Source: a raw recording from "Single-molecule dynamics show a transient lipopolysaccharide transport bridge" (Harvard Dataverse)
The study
The authors film single dye-labelled subunits of the machine (LptA, B, C, D or E), which carries LPS from the inner to the outer membrane, in bacteria (inferred to be live Escherichia coli).

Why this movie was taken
It is one of many recordings in an arabinose series (labels 0, 1, 5, 15, 30; concentrations unknown). Cells carry arabinose-inducible LptC(G153R), a mutant with disrupted binding to LptA; here the dose label is 5. Yellow to white: labelled LptC, the inner-membrane-anchored subunit (dye unknown; whether the labelled copy is the mutant is not stated). Blue: cell bodies from one inverted phase-contrast still taken about 30 s earlier, repeated in every frame, so it cannot show change and may be offset. TIRF lights only the cell side next to the coverslip. 150 frames, 0.10 s apart, 0 to 15.2 s, the start of a 51 s recording; no stimulus. Crop 30.7 µm wide, 0.080 µm per pixel, smoothed, static background subtracted, fixed contrast, no bleach or drift correction. Spots can vanish by bleaching, blinking or leaving the lit zone; some may be dye on the glass. Brightness and spot counts are not comparable between movies.

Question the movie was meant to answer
How do labelled LptC spots behave over time, staying in place or moving, in cells induced to make LptC(G153R)?

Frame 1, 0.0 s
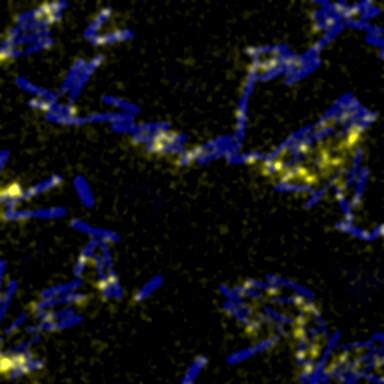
LPS is finished on the outer face of the inner membrane of these bacteria and must cross the watery periplasm to reach the outer membrane. Other work shows that the ATPase LptB powers LptF and LptG, which pull LPS out of the membrane and pass it to LptC; LptC hands it to LptA, which bridges to LptD and LptE in the outer membrane. LptC has a single membrane helix and a periplasmic domain that docks on LptA. A complete bridge should therefore tie LptC to the slow-moving outer membrane, whereas LptC outside a bridge should wander in the fluid inner membrane. LptC(G153R) binds LptA poorly, so the experiment asks whether making it leaves more labelled LptC free; if the labelled copy is wild type, the mutant could act by competing for LptB2FG.

At the start, labelled LptC lies mostly on or beside the clumped rods, as discrete spots in some cells and merged patches in crowded groups, while several neighbours carry almost none. That unevenness probably reflects labelling, expression or TIRF contact. The brightest patches likely hold several molecules, and some may be dye on the glass. One exposure cannot separate bridged from mobile LptC; persistence over the next seconds can.

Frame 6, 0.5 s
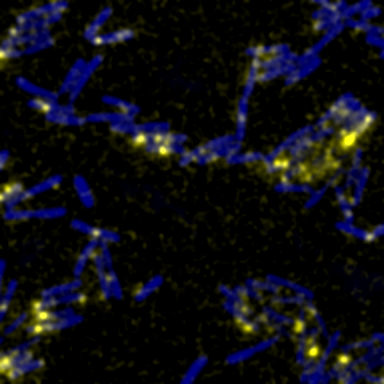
Labelled LptC already appears to fall into two behaviours. Most of it reshuffles from one 0.1 s exposure to the next: spots in the lower part of the large clump and in the looping group of cells form, blur and vanish without holding a position. A single-helix protein loose in the inner membrane would do this, since at typical rates for such proteins (about 0.1 µm²/s) it covers roughly 0.2 µm per exposure. Blinking, bleaching or leaving the lit zone would look similar in such crowded cells.

A minority stays put. The stillest is a compact spot at a rod end on the flank of the looping group, which keeps its place to within about 0.1 µm in every exposure. The spot at the edge of the large clump also holds its place, though it broadens after a second spot shows up beside it at 0.3 s, probably a neighbour now overlapping it. A fainter spot partway along the thin vertical-lying rod barely shifts. These could be LptC held in bridges, but half a second is too short to exclude slow diffusion, clusters or glass-bound dye.

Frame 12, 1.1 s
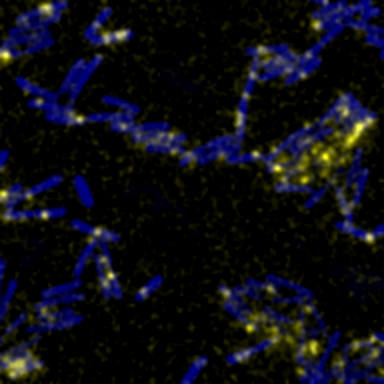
Labelled LptC remains mostly mobile, and one of my best candidates for a held molecule has weakened. The bright spot at the edge of the large clump stays compact until about 0.8 s, dims at 0.9 s, and by 1.1 s is replaced by a streak roughly 2 µm long following the rod. That is too long for one slowly diffusing LptC in 0.3 s, and fainter signal already lay along this cell. More likely, several molecules overlapped there, then some bleached or dispersed along the inner membrane. A lasting bridge no longer explains the whole spot.

Other LptC is steadier: signal on the bent cell at the far edge, at the junction of the splayed rods, and on the thin vertical-lying rod stays close to its earlier place. Bridges to the outer membrane could hold these, though glass-bound dye could too. The bright spots in the mid-chain group and the lower-left stack are largely lost, through bleaching, blinking or movement.

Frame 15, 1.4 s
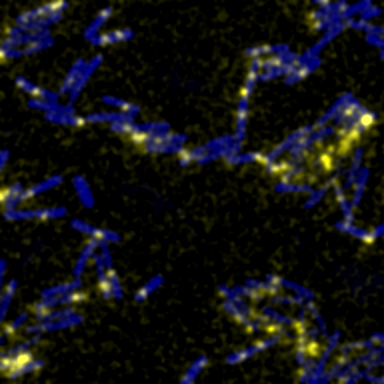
Labelled LptC keeps redistributing within cells, while a few sites hold it a little longer. Along the edge of the large clump, the streak gives way to signal concentrated at one rod end: its brightest part lies about 0.8 µm closer to that end by 1.2 s, then stays there and tightens into an intense round spot at 1.4 s. That first shift is large for one inner-membrane protein in 0.1 s, so several molecules probably overlap, some fading as others reach or light up at the end. A bridge could now hold LptC there, but 0.2 s of stability does not show it.

On the thin vertical-lying rod, the earlier signal stays roughly in place while a second spot about 2 µm away, already dimly visible at 1.1 s, doubles in brightness at 1.3 s without moving. It is therefore probably a different molecule, joined by another or emerging from a dim state. LptC on the bent cell and at the splayed-rod junction remains near its earlier positions despite broadening briefly. These sites remain the better candidates for anchored LptC, although glass-bound dye is still possible.

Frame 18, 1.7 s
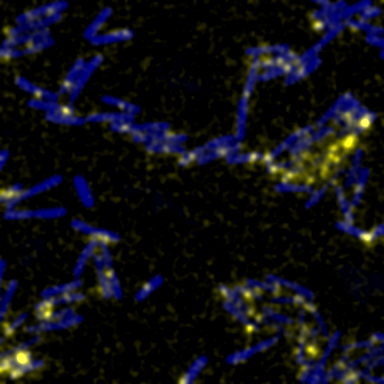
Labelled LptC at the clump's rod end behaves more like several molecules visiting one place than one held copy. The intense spot spreads and dims at 1.5 s, brightens again at 1.6 s, and by 1.7 s is compact within about 0.3 µm of its 1.4 s position. Meanwhile a separate spot lights up 1.5–2 µm along the cell and shifts between exposures. Mobile LptC that turns back at the pole, where the curved membrane also piles up in projection, could produce this, as could blinking of a held molecule.

Two earlier candidates for bridged LptC weaken: the first spot I followed on the thin vertical-lying rod is lost in a single exposure after 1.5 s, and signal at the splayed-rod junction nearly disappears at 1.6 s, then returns as a smear along the membrane. Bleaching or blinking could explain the first; the smear suggests motion or a different molecule. The thin rod's upper spot dims to about half but keeps its place within about 0.2 µm. The bent-cell spot does the same while brightening and dimming, so these two remain the best candidates for anchoring, or for glass-bound dye.

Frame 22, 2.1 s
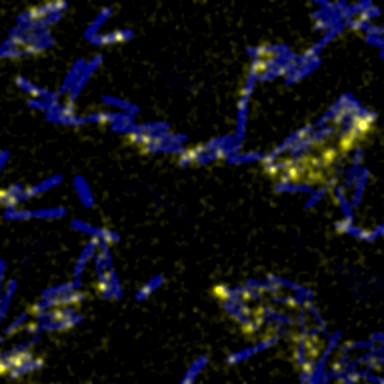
Labelled LptC keeps exchanging between brief concentrations and diffuse membrane signal, and the bent-cell anchoring candidate has weakened. Its spot dims from 1.9 s without clearly moving, which fits bleaching, blinking or loss of one overlapping molecule. By 2.1 s signal gathers about 2 µm away where the cell meets its neighbour. Fainter LptC already lay there, so this need not be the same molecule relocating.

At the end of the looping group, existing signal becomes an intense spot at 1.9 s and stays within about 0.2 µm through 2.1 s. Mobile molecules converging at a pole, a blinking dye switching on, or a newly captured LptC could each explain it. In the clump, rod-end LptC spreads again and recondenses, while its partner 2 µm away holds nearly still until 2.0 s.

The thin rod's upper spot persists in place, and LptC reappears within about 0.3 µm of the lost lower spot at 2.0 s, by blinking or fresh arrival. On the isolated short rod, a lone spot has crept about 0.9 µm from one pole toward mid-cell since the start, as one mobile LptC should.

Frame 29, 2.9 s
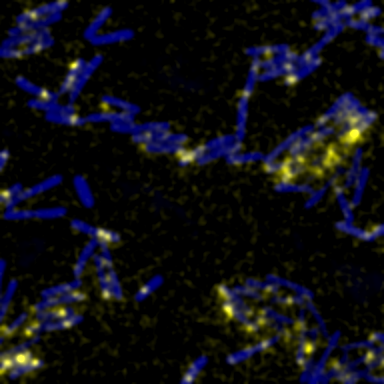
Labelled LptC still mostly relocates within cells, though a few places keep it. The intense spot at the end of the looping group loses at least a third of its brightness by 2.3 s and about half by 2.6 s, while the remaining signal stays within about 0.5 µm through 2.9 s. That fits overlapping molecules, some of them bleaching, blinking or leaving. A second bright spot then appears about 1.5 µm along the cell, too far for one slow LptC to jump in 0.1 s.

In the clump, rod-end LptC and its partner merge into a streak at 2.4 s, then one spot between them at 2.7–2.9 s. Neither original site held its LptC, which argues against lasting bridges there.

A nearly dark rod beside the upper chain gains a polar spot. Cells share no inner membrane, so this LptC came from the cell's unlit side or blinked on.

The upper spot on the thin vertical-lying rod stays visible in every exposure and within about 0.2 µm, so by now it has held for some 2 s and is a strong anchoring candidate.

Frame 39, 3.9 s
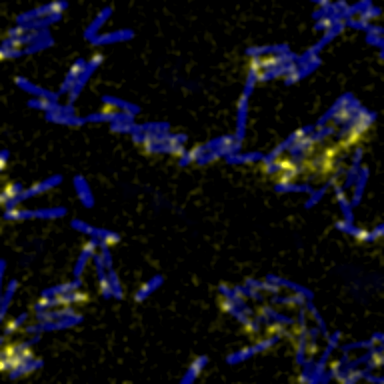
Labelled LptC now shows a clearer mix: some sites keep signal for about a second or longer while other molecules vanish or move within a few exposures. At the clump edge, the spot between the two former sites holds within about 0.3 µm until 3.7 s, then spreads into a streak by 3.9 s. A deeper clump spot drifts about 0.5 µm or less, and signal at the splayed-rod junction stays within a similar range while its brightness fluctuates. The thin rod's upper spot has kept its place within about 0.3 µm for roughly 3 s, until 3.7 s, then fades as another spot lights up about 0.9 µm along the cell. Loose LptC would usually spread farther along the membrane in that time, so bridges may hold some molecules here, though overlapping molecules or glass-bound dye remain possible.

In the looping group, one spot peaks at 3.1 s and another, about 1.6 µm away, at 3.2 s; both fade quickly, probably separate mobile or blinking molecules. A spot in the hooked part of the chain nearly disappears at 3.6 s, then returns in place, favouring blinking or repeat visits over permanent bleaching.

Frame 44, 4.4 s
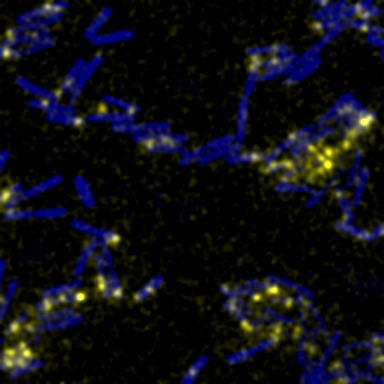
Labelled LptC still splits between sites that keep it and membrane where it redistributes. The deeper clump spot is now the strongest anchoring candidate: it stays within about 0.3 µm through all six exposures, and at 4.4 s a second spot brightens about 1 µm away, where weaker signal already lay. Signal at the splayed-rod junction also holds within about 0.3 µm. Bridges could explain both, as could glass-bound dye.

Along the clump edge, the streak contracts toward the rod end from 4.1 s, its brightest part shifting over 1 µm in 0.3 s. That is too fast for one slow LptC, so several molecules probably fade and light up in turn. In the chain beside the clump, a spot appears at 4.0 s, stretches by 4.3 s and dims, consistent with slow diffusion. The bent-cell signal recovers in place at 4.2 s, then fades, favouring blinking or repeat visits.

From 4.2 s, the looping group and lower-left stack brighten together; a slight focus change could contribute, so I do not read this as LptC recruitment.

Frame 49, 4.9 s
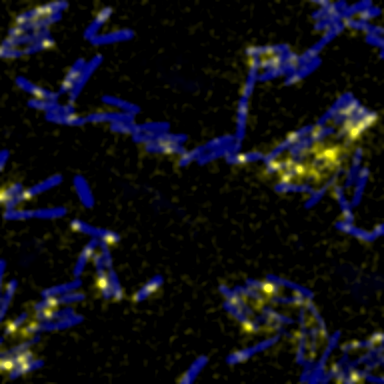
Labelled LptC now shows more short-lived holding. In the deep clump, the two spots about 1 µm apart both stay within roughly 0.3 µm until 4.7 s; the lower one is then lost within a single exposure, while the upper remains. Sudden loss without spreading fits a held molecule bleaching or blinking better than slow escape along the membrane.

In the rods just above the lower-left stack, elongated LptC signal becomes a compact spot by 4.6 s and barely moves thereafter. Two spots in the stack itself hold from 4.5 to 4.8 s, then one dims. LptA-docked bridges could pause LptC this way, but so could binding to LptB2FG, clusters or glass contact.

Elsewhere LptC still turns over. At the clump's rod end, the brightest part moves back about 1 µm. Where the chain meets the clump, signal shifts 1.2 µm at 4.6 s, too far for one slow LptC, then stays put, so a different molecule probably became visible.

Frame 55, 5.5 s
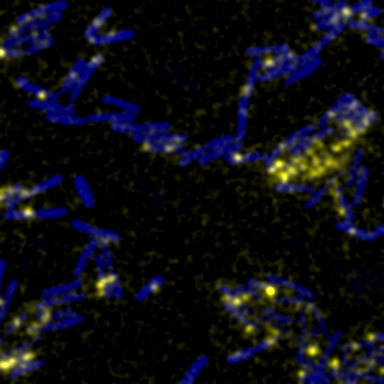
Labelled LptC loses its best-held position in the clump while other sites keep theirs. The deep clump spot stays within about 0.3 µm until 5.2 s, then broadens, and by 5.5 s merges into signal spread along the rods. An LptC released from a bridge would disperse this way, but overlapping mobile molecules, or bleaching amid neighbours, could look the same. Having held for roughly 2 s, it now fits temporary anchoring better than permanent.

The bright looping-group spot stays within about 0.3 µm throughout, fading and recovering, so it becomes the leading candidate for bridged LptC or glass-bound dye. Where the chain meets the clump, LptC drifts about 0.5 µm by 5.1 s, then wanders less, consistent with slow, confined motion.

Elsewhere, the spot atop the inverted-V cells drops sharply after 5.0 s, probably bleaching, blinking or leaving the lit zone. Above the bent cell, signal shifts about 1.2 µm and back between 5.3 and 5.5 s, more likely separate molecules alternating than one LptC travelling.

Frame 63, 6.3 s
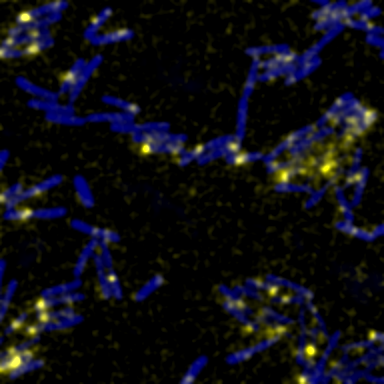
Labelled LptC stays put at a few sites while much of the clump's bright population thins out. The bright spot between the looping group and the crowded corner cells holds within about 0.2–0.3 µm in every exposure and becomes a leading candidate for bridged LptC, or for glass-bound dye. The former leader in the looping group flickers at 5.7 and 5.9 s, each time recovering within about 0.4 µm, so blinking or overlapping molecules fit better than escape.

In the clump, a streak along the outer rod brightens at 5.6 s and breaks up from 5.8 s, consistent with several mobile or blinking molecules. Another clump spot stays within about 0.5 µm from 5.8 s, though it stretches briefly.

On the inverted-V cells, most signal is lost in one exposure, leaving one spot nearly still. The thin rod's upper spot holds until about 6.1 s, then vanishes without visibly spreading. Bleaching, blinking or leaving the lit zone could explain both losses. On the isolated short rod, LptC has continued toward the opposite pole, about 1.8 µm from its starting place at 0 s, and is lost after 6.0 s, a clear case of slow travel along one membrane.

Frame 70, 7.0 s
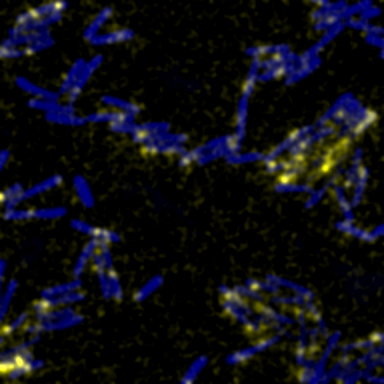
Labelled LptC loses several of its steadiest spots, largely where they stood. The leading candidate, between the looping group and the corner cells, keeps its position but dims stepwise from 6.6 s to about half by 6.8 s and less by 7.0 s, as several copies bleaching in turn would. The spot where the chain meets the clump drops out in one exposure after 6.5 s, with only a weak return at 6.8 s, and the mid-chain edge spot holds within about 0.2 µm until 6.9 s before fading. Loss without visible travel favours held LptC, or glass-bound dye, bleaching or blinking over gradual escape from a bridge.

Of two bright clump sites, the inner fades at 6.7–6.8 s and regains signal by 7.0 s within about 0.2 µm, now drawn into a streak, while the one at the lower edge dims by about a third and recovers without ever going dark. Blinking of held molecules or repeated visits could explain this.

In the looping group, a bright spot lights up at 6.5 s and fades by 6.8 s, while another drifts about 0.3–0.4 µm over the interval, consistent with slow or confined LptC motion.

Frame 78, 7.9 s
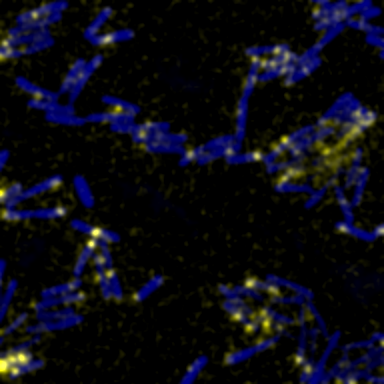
Labelled LptC shows both slow travel along the membrane and short-lived holding. On the clump's outer rod, one spot shifts in small steps about 0.8–0.9 µm along the cell by 7.9 s, as a single LptC loose in the inner membrane might. In contrast, a spot on the rod joining chain to clump appears by 7.3 s and stays within about 0.3 µm, making it a new candidate for bridged LptC.

The clump's lowest bright spot dims until 7.5 s and is then overlaid by a short streak, yet compact signal is still in the same place at 7.9 s. Mobile LptC passing a steadier emitter fits this better than release from a single bridge. A mid-chain spot peaks at 7.3–7.5 s and falls to about a third in place by 7.8 s, favouring bleaching or blinking of some copies over slow escape.

On the isolated short rod, signal brightens at the opposite pole by 7.3 s, then at the original pole again. That is roughly 2 µm, so separate molecules probably take turns being visible.

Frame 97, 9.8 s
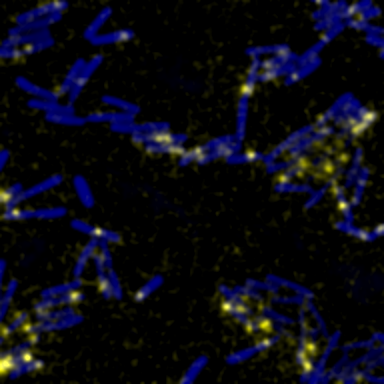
Labelled LptC at several places dims and recovers rather than shining steadily, so I trust recurrence less as evidence for a lasting bridge. The candidate on the rod joining chain to clump is lost by 8.2 s; a spot seen there at 9.8 s lies about 0.5 µm away, so continuous anchoring is no longer supported. On the thin vertical-lying rod, LptC brightens up to 9.1 s, falls to about a third at 9.5 s, then recovers by 9.8 s, never leaving a stretch of roughly 0.5 µm. The inverted-V apex also loses and regains signal in place. Slow confined motion with blinking, repeat visits or glass-bound dye could explain both.

Along one inverted-V leg, a spot stays put from 8.2 to 8.8 s, then shifts slightly, halves by 9.2 s and is mostly lost by 9.5 s, consistent with brief holding followed by bleaching, blinking or release.

At the clump's rod end, the brightest part shifts about 1 µm between 8.2 and 8.8 s, yet signal remains in that polar stretch through 9.8 s. Several mobile LptC molecules confined by the pole probably fit better than one bridge.

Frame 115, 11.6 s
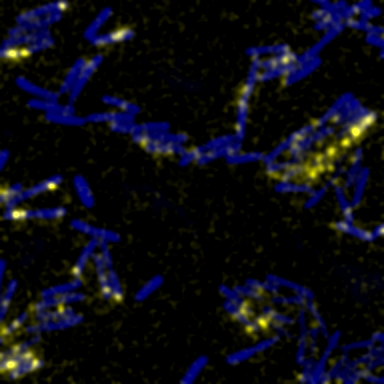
Labelled LptC shows its most convincing holding on one of two rods that converge above the inverted-V cells. A spot near their meeting point lights up at about 9.9 s and then stays within about 0.1–0.2 µm in nearly every exposure, far stiller than its neighbours, so a bridge could hold it, though glass-bound dye remains possible. On the other rod, a polar spot appears by 10.1 s but wanders back and forth over about 0.7 µm, more like LptC confined by the pole.

Elsewhere holding ends. The spot on the splayed rods trailing from the clump barely moves until 10.4 s, then flickers and fades by 11.2 s, consistent with release or with bleaching. The spot joining chain to clump creeps about 0.5 µm along its cell before it is lost by 10.3 s, so it was moving rather than held.

Motion is clearest on one inverted-V leg, where LptC drifts about 1 µm in small steps from 10.6 to 11.8 s. On the thin rod, a second spot lights up about 1.2 µm from the upper one, which stays visible. In the clump, a beaded row over 6 µm long emerges by 11.3 s; many molecules probably mark membranes of end-to-end cells.

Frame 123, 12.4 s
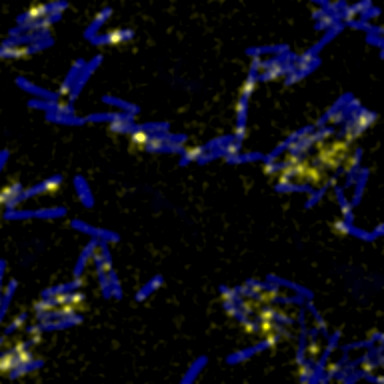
Labelled LptC gains two short-lived holding sites in the chain of cells, while my steadiest site ends. The mid-chain spot becomes intense at 11.7 s and stays within about 0.3 µm through 12.4 s. A second, about 4 µm along the chain, lights up by 11.8 s, holds similarly and dims from 12.3 s. Bridges could capture LptC this way, but a dye switching on over glass or a held cluster would look the same.

Of the two converging rods, the polar spot keeps to its stretch near the pole, whereas the spot near the meeting point stays bright and still through 12.2 s, then drops to background in a single exposure, after about 2.3 s in one place. One-step loss without travel is how a single held dye bleaches or blinks off, so this is the best candidate here for one immobile LptC, although dye on the glass would behave alike.

In the clump, the beaded row breaks up within about 0.4 s, and scattered LptC signal remains across neighbouring rods. That alignment was therefore probably a brief coincidence of mobile or blinking molecules, although signal keeps returning at the rod end.

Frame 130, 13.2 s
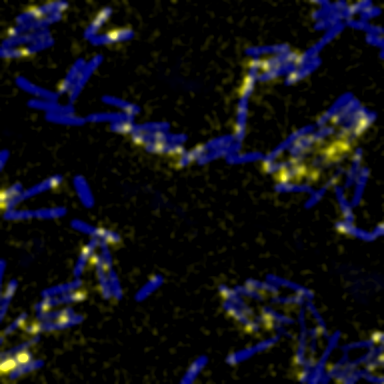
Labelled LptC at the mid-chain site dims and recovers in place while neighbouring signal multiplies around it. The mid-chain spot loses roughly a quarter of its brightness by 12.6 s, regains it by 12.8 s, then weakens again after 13.0 s, staying within about 0.3 µm. Meanwhile several weaker LptC spots become visible along about 4 µm of the chain. That span is too long for one released molecule, so held or blinking LptC among mobile neighbours fits better than a bridge letting go.

The polar spot on the converging rod fluctuates, halving at 12.6 s and recovering, as it shifts within a stretch of about 0.7 µm. Over some 3 s it has stayed near the pole without staying still, which suggests confined, mobile LptC more than a bridge.

In the clump, scattered signal gathers by 13.0–13.1 s into a streak about 2.5 µm long, roughly one rod, then shortens. Several molecules probably share that cell's membrane. The thin rod's upper site brightens again at 13.0 s within about 0.2 µm, and the lower-left corner cells flare, fade and flare again; blinking or repeat visits could explain both.

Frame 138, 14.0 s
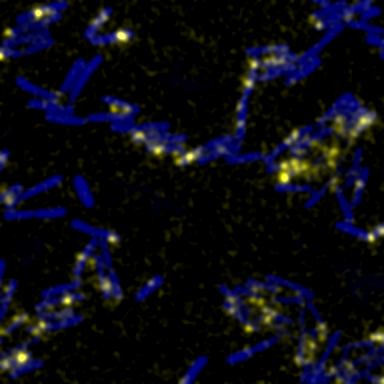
Labelled LptC flares at the clump's lower edge: one spot stays saturated and within about 0.2 µm from 13.2 to 14.0 s, while LptC deeper in the clump breaks out of its streak and scatters along neighbouring rods. A compact spot has marked this exact place in most exposures since the start, so a long-lived cluster or glass-bound dye probably sits there, and the flare is extra LptC overlapping it rather than one newly bridged molecule. On the thin vertical-lying rod, the upper signal also stays visible, shifting no more than about 0.4 µm, which fits confined motion or loose holding.

The polar candidate on the converging rod fades in stages over about half a second after 13.3 s, without travelling away, favouring bleaching or blinking of more than one copy over slow escape. On the bent cell, the end spot is lost by 13.8 s, and signal more than 2 µm away appears by 13.9 s, too far for one slow LptC, so another molecule probably became visible. Of the lower-left corner spots, one fades by 13.7 s while the other dims and recovers in place by 14.0 s, again suggesting blinking or revisiting.

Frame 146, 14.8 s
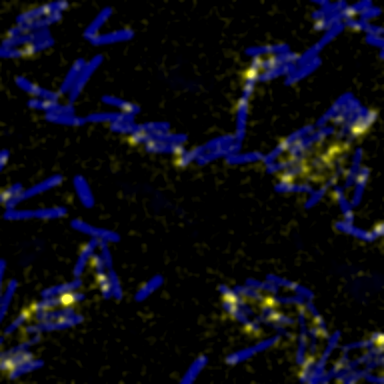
Labelled LptC at the clump's lower edge now looks like several molecules: the spot falls from saturation to about half by 14.4 s, yet compact signal stays within about 0.3–0.4 µm through 14.8 s. Bleaching or blinking of some copies, or mobile LptC leaving a steadier emitter behind, fits better than escape from a single bridge. Deeper in the clump, a patch holds similarly, though it stretches at times, so neighbours probably overlap. At the rod end, the brightest part moves inward about 0.9 µm, mostly in small steps, as slow inner-membrane diffusion could produce.

In the rods above the lower-left stack, a spot drops to less than half in one exposure after 14.1 s, then brightens intensely in place at 14.6 s, favouring a held, blinking dye or repeat visits. On the V-shaped pair, end signal weakens, extends along the arm by 14.4–14.5 s, then disappears, consistent with LptC release before bleaching or with separate molecules.

On the thin rod, a brighter spot lights up about 0.8 µm from the upper site at 14.5 s and stays there, while weaker LptC remains at the old site. Two molecules therefore fit better than one that moved and was caught.

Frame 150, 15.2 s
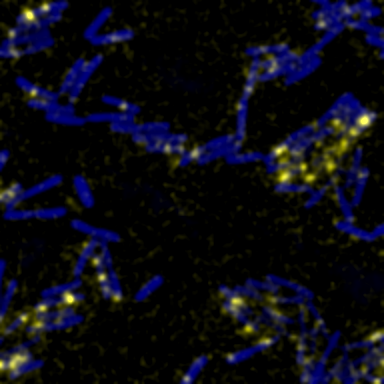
Labelled LptC ends this stretch still mixing motion with brief holding. At the clump's rod end, the brightest part steps back outward about 0.9 µm, reversing its recent inward shift, as slow LptC confined near a pole could do. At the lower edge, brighter signal appears about 0.5 µm beside the steady site at 14.9 s and overlaps it again by 15.2 s, as mobile LptC passing a fixed emitter would.

On the thin rod, the bright upper spot fades in place to under a third by 15.2 s, favouring bleaching, while weaker LptC stays at the older site. The intense spot above the lower-left stack dims at 15.0 s, then recovers within about 0.2 µm, making it a candidate for held LptC or glass-bound dye.

Across these 15 s, most LptC steps about 0.2 µm per exposure or blinks, and few spots keep truly still for a full second. One compact spot, at a rod end on the looping group's flank, never moves more than about 0.1 µm and never bleaches, so it is more likely a cluster or glass-bound particle than one bridged LptC. This fits mobile LptC with rare, brief anchoring, but cannot attribute the mobility to G153R without the other doses.

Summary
LptB2FG uses ATP to extract LPS from the inner membrane and passes it to LptC, which hands it through LptA to LptD and LptE in the outer membrane. A completed bridge should hold LptC nearly still, as happens to another inner-membrane protein, TolA, when a colicin bridges it to the outer membrane (PMC5852019); unbridged LptC should diffuse.

Over 15.2 s, labelled LptC kept rearranging, typically stepping about 0.2 µm per exposure. On an isolated short rod, a lone spot crept about 1.8 µm from one pole toward the other between 0 and 6.0 s, pausing near 2–4 s. One clump spot stepped 0.8–0.9 µm from 7.0 to 7.9 s, and another drifted about 1 µm along an inverted-V leg from 10.6 to 11.8 s. Fewer sites held: the thin rod's upper spot from 0.7 to 3.7 s, the deep clump spot for about 2 s until 5.2 s, and a spot near the converging rods from 9.9 to 12.2 s, lost in one exposure. A polar spot that lasted about 3 s wandered over 0.7 µm.

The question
The movie answers partly: labelled LptC shows both behaviours, but motion dominates. Among roughly 300 well-separated tracks of a second or more, only 2–3% kept their scatter below 0.1 µm for their first second; most apparent holding, within 0.2–0.4 µm, overlaps what slow or confined diffusion gives. Jumps over 1 µm in one exposure probably reflect different molecules.

Crowding, blinking and possible glass-bound dye prevent reliable fractions or bridge lifetimes; disappearance does not measure unbinding. The movie cannot show that G153R mobilises LptC: two uninduced fields gave the same typical step. They had more still tracks (roughly 10–20%), but so did a second field at this dose, so fields differ too much to read a dose effect.

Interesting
First, a compact spot at one rod end on the lower-left edge of the looping group is visible essentially throughout, within about 0.1 µm and with steady brightness, while other spots last about a second. A multi-copy cluster or glass-bound particle fits better than one bridged LptC; a weaker one lies at the clump's lower edge. I am sure of the persistence, unsure of the cause. Unlabelled-strain controls and two-colour LptC–LptD tracking would test this.

Second, LptC keeps reappearing at the clump's rod end, including 2.1, 11.6 and 15.2 s. The pole could retain LptC, or simply reflect diffusing molecules and concentrate them in projection. Confidence in polar retention is low; compare three-dimensional tracks with a freely diffusing membrane protein and simulations on the same cell shape.

Third, the clump stays rich in LptC signal while the isolated thick rod near the converging pair shows almost none at any time. Expression, dye access, viability or TIRF contact could differ. The contrast is clear, its cause is not; total-protein staining, viability dye and wide-field imaging would separate these.

